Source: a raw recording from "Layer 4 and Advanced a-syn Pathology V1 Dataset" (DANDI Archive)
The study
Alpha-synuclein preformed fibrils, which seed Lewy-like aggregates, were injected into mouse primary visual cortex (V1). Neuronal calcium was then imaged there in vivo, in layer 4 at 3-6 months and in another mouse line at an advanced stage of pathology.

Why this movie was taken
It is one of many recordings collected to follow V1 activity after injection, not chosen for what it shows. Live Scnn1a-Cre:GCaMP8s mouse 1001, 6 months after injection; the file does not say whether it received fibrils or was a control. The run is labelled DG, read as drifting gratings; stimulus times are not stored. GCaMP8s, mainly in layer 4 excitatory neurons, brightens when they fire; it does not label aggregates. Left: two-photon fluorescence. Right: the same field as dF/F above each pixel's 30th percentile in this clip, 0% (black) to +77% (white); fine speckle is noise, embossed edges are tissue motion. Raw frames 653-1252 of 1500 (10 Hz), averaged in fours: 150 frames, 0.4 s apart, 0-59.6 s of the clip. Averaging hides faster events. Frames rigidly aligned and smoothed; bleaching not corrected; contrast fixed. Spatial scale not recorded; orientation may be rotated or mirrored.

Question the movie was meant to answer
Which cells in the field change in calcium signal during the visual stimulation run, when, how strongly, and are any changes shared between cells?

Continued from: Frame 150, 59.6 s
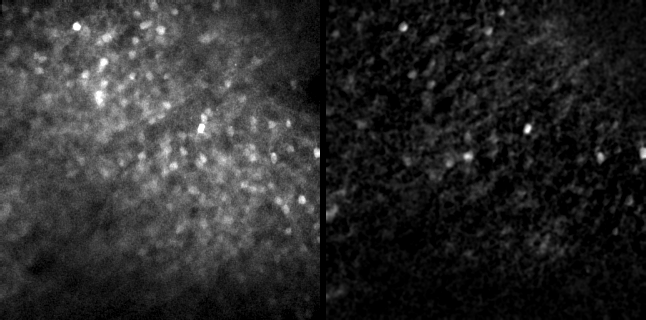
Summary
Layer 4 excitatory cells receive thalamic visual input, excite one another and are restrained by local inhibition. Spiking admits calcium, which brightens GCaMP8s until pumps and exchangers clear it.

Activity here stayed sparse and passed between changing sets of cells. A left-edge soma led from 0 to about 3 s, a compact soma inward of it from 3.6 to 5 s, then central neighbours at 7-9 s. A broader ensemble, including the first leader, overlapped at 13.6-15.2 s. In a local burst from 18.8 to 20 s, one soma faded as its neighbour grew. Four separated cells overlapped at 23.2-24.0 s. After a lull at 25.2 s, the far-end soma was again strong from 27.2 s. Central cells overlapped at 28-31 s, a modest ensemble at 35 s, and two dense-group cells from 38.0 s. One member of the bright resting pair dominated at 46-48 s. A wider ensemble at 49.2 s became a local burst by 49.6 s, another formed around 53-54 s, and a lull at 57.2 s preceded the last small ensemble.

Diffuse signal rose and collapsed repeatedly, by up to about a quarter of the field's baseline. Somata usually kept or gained contrast as it rose, so it is probably mainly shared neuropil activity; displacement added to some moments, such as 9.2 s and 58-59.6 s.

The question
The movie answers it partly. It shows which cells changed and when: for example the left-edge soma (0 and 14.4 s), a soma between the dense group and centre (10.0 and 40.8 s), the far-end soma (23.2 and 27.6 s), the brightest resting soma (16, 24 and 51-57 s) and the bright-pair member (46-48 and 53-59 s). Strength is only approximate: the strongest, such as the far-end soma at 23.2 and 27.6 s, reach the display's +77% ceiling, while many others are modest. Changes are partly shared, most convincingly at 13.6 and 49.2 s, yet cells start and stop separately. The diffuse rises are shared across the field, but similar ones occur in a spontaneous-activity recording from another mouse, so they are not evidence of a grating response. Without stimulus times or treatment identity, neither visual responses nor pathology can be judged.

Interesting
1. Somata and diffuse signal separate. Four cells are strong at 23.2-24.0 s and central somata stay raised at 31.6 s with little background, while at 46.0 s the central ensemble is largely gone as background returns. Neuropil may carry inputs that do not make these cells fire. Confidence is moderate for the separation, low for the cause. Record with a calcium-independent structural marker, running and pupil size, and image labelled thalamic axons.

2. Close neighbours differ in how they share activity. At 19.2-20.0 s one soma fades as its neighbour peaks, whereas the adjacent central pair fades and rises together at 40.4-44.4 s, with only their relative strength reversing. Different tuning, shared input or local inhibition could produce these patterns. Confidence is moderate for the timing, low for the cause. Map each cell's tuning, then stimulate one optically while recording the other.

3. A thin process brightens beside the bright resting pair at 49.6 s and, along much the same path, at 53.2-53.6 s. It could be a dendrite receiving calcium during spiking or synaptic drive. Confidence is low, since its parent is uncertain. Sparse labelling with fast volumetric imaging could trace it and time its signal against the soma.

